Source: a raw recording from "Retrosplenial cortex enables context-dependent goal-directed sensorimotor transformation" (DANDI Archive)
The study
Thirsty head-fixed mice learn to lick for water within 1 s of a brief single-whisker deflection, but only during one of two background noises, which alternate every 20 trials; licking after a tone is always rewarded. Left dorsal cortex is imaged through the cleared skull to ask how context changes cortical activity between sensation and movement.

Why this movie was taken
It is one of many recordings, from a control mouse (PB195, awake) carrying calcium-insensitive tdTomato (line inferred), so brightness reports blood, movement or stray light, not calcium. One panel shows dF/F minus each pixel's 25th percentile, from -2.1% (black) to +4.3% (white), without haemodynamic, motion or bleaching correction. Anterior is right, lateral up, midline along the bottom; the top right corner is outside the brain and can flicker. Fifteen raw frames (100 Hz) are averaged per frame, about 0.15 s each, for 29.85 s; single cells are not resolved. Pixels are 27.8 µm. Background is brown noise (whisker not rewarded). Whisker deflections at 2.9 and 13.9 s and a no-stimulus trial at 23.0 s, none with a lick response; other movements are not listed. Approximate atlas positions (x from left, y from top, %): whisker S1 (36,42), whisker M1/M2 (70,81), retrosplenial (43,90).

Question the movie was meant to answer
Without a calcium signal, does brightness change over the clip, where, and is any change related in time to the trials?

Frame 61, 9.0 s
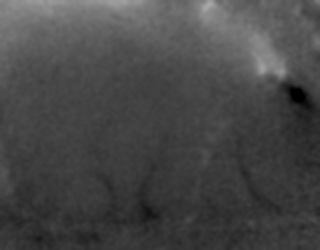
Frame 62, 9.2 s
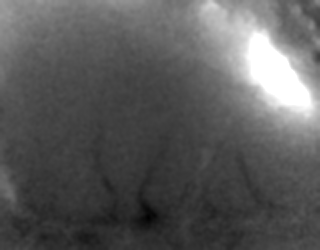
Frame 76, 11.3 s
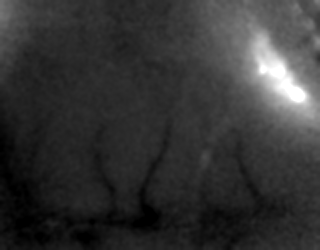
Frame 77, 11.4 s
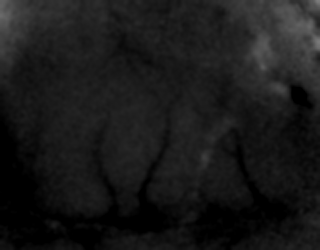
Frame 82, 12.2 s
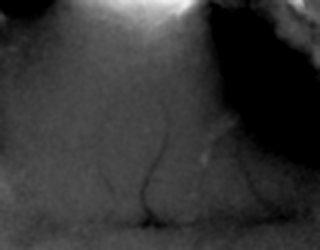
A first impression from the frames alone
The sinus changes in segments bounded by the vein junctions, often first at or posterior to (downstream of) the central junction. Seen: the sinus rarely switches as one line. At 8.4 to 10.9 s darkness appears at the central junction and then posterior to it, while the anterior sinus is still neutral or bright. At 12.3 to 12.8 s it clears posteriorly first and stays dark further forward. At 15.3 and 18.3 to 19.5 s the bright stretch lies between the central and posterior junctions, and the anterior sinus becomes a bright band only by 21.3 s. Known: sinus blood flows anterior to posterior. Inference: each segment may take on the optical state of blood arriving from local veins, so the 0.6 to 1 s lag would be partly blood transit and mixing. A sinus held in dura should change volume little, so this would favour altered haemoglobin content or oxygenation over vessel emptying. Against: at 26.4 to 27.2 s the darkest part is anterior to the junction, although the anterior vein was also the darkest vein then.

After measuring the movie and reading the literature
Midline vein behind one junction changes separately
In one mouse without a calcium signal, a short stretch of the large midline vein behind one vein junction brightens and dims partly independently of the stretch in front, but nothing shows blood being carried backwards and movement may contribute.

The tests that would settle cause (flow, a second wavelength, raw motion registration) could not be run, and replication is poor: a split near the central vein junction tops the list in 2 of 5 testable tdTomato movies, both from one of three mice, and only in 1 of 5 by bootstrap median.

What is seen. In the main movie the sinus in front of the junction moves together (r 0.90-0.94), while the stretch behind follows it less well (0.51 and 0.32). The boundary sits at x~147 and survives removal of background light, with a wide bootstrap interval. There is no boundary at the anterior junction. Four of the reader's five episodes are broadly there, one with reversed order; 15.3 s is not. The split is mainly late: before 10.8 s the two sides agree at 0.88-0.97.

Transit is not established. Upstream sinus alone does not predict the posterior stretch (R2 -0.00) and the posterior vein does (0.63), but upstream sinus raises the two-vein fit from 0.56 to 0.68. One bin just behind the junction trails the anterior sinus by 0.15-0.37 s in all four windows, as transit would predict; the next bin downstream does not (0-0.10 s), so the delay does not accumulate. The anterior sinus trails the veins by 0.45-0.6 s, cause untested. The assumed flow direction is unsafe, because mouse sinus blood also leaves forwards.

My preferred reading, at about 40%, is overlap in projection of a lateral venous compartment with the sinus proper. Behind the junction a lateral strip follows the posterior vein and a medial strip follows the anterior sinus, with both supported at 1 of 2 positions. Against it, the medial strip fails to follow the anterior sinus early in the clip, and the anterior vein also predicts the posterior block (0.41), so vein specificity is weak. Two vessels, a lacuna and unmixed streams cannot be separated here.

Movement is a serious rival. The largest rise coincides with edge flicker and the profile over the junction is largely antisymmetric, although neighbouring bins are symmetric and slow events lack such a step. Skull scatter, flank choice near the veins and local background removal could each contribute.

The sister session does not show the same two-block pattern, and three others show mostly coherent sinuses. Searched source passages do not discuss veins. Eyre et al. already show midline venous compartments with different time courses. What remains is one descriptive case.

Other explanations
MOVEMENT, TILT OR EDGE LIGHT as the main cause (about 30%). For: the largest posterior rise (-0.03 to 1.11%, 18.0-18.45 s) coincides with edge flicker; the junction bin x140-158 has a largely antisymmetric leading mode, as in-plane shift gives; the split is mainly after the 11-12 s disturbance. Against: split survives regression of 5 background components; neighbouring bins x118-138 and x162-182 are symmetric (1.0, 0.99); the 8.9-11 s and 26-27 s changes have no such step.

SERIAL FRONT-TO-BACK TRANSIT AND MIXING (reader; about 15%). For: posterior block follows its vein; anterior sinus trails the veins; the bin just behind the junction (x134-150) trails the far anterior sinus by 0.15-0.37 s in 4 of 4 windows; upstream sinus adds to both veins (0.56 to 0.68); late in the clip the anterior vein correlates with the anterior sinus at 0.6 s delay (r 0.79). Against: the next bin downstream, x118-134, has lag 0-0.10 s in 4 of 4 windows, so the delay does not accumulate; no ordered gradient along the anterior sinus; upstream sinus alone R2 -0.00; anterior vein cross-validated R2 -0.07 for the anterior sinus; no boundary at the anterior junction. In the sister session the far anterior lags mid sinus by 0.3-0.45 s, the wrong way, and the edge of the dark patch advances about 0.6 mm backwards then reverses.

DRAINAGE DIVIDE, opposite flow on the two sides (about 10%). For: mouse sagittal sinus also drains forwards, so the reader's fixed direction is unsafe. Against: no ordered lags; flow unmeasured.

Remaining 5%: other.

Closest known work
NEAREST: PMC11931294 (opened), Eyre et al. 2025: in awake mice total haemoglobin falls early in large veins draining to the sagittal sinus, and in meningeal veins, at locomotion onset, and vein types recover differently. Same: midline venous compartments separable by their optical time course. Differs: four-wavelength reflectance with locomotion; no split along or across the sinus in the passages read. Left as new: only the description of a split near one junction in one mouse.

PMC10944460 (opened), Nat Commun 2024: mouse sagittal sinus imaged for caudo-rostral flow; near Bregma +0.6 mm it splits into two parallel vessels, one above the other. Same: parallel midline venous streams. Differs: MR angiography and histology, vertical not side by side, and probably anterior of this boundary.

PMC4181491 (abstract only): most dural vessels constrict during locomotion; bears against assuming the dural side is fixed.

PMC6893036 (opened, term search only, no match).

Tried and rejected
Posterior-moving fronts: sub-frame lags in four windows and lags against a mid-sinus reference with a phase-randomised null: no ordered front, apart from a 0.15-0.37 s delay confined to one bin behind the junction. Anterior-junction boundary: absent. Edge-light regression: central boundary survives. Upstream-plus-vein prediction: mixed. Moving patch in the sister session: edge reverses, both signs occur.

Could processing produce it? In part. Widefield projection and skull scatter merge neighbouring vessels, so they can create a 'segment' where two vessels overlap. My lateral flank crosses the veins near x~110 and x~145, beside the boundary; the split also appears with the medial flank only, and x118-138 was chosen between the veins. Local background removal leaves negative surrounds (r=-0.84 with the posterior block at y214), which may distort strip correlations. Averaging 15 raw frames (0.15 s) hides faster fronts: 0.15 s over ~4 mm is ~28 mm/s. Clipping was excluded. A per-pixel percentile is a constant offset and cannot change correlations. The 30 s excerpt holds few independent episodes.

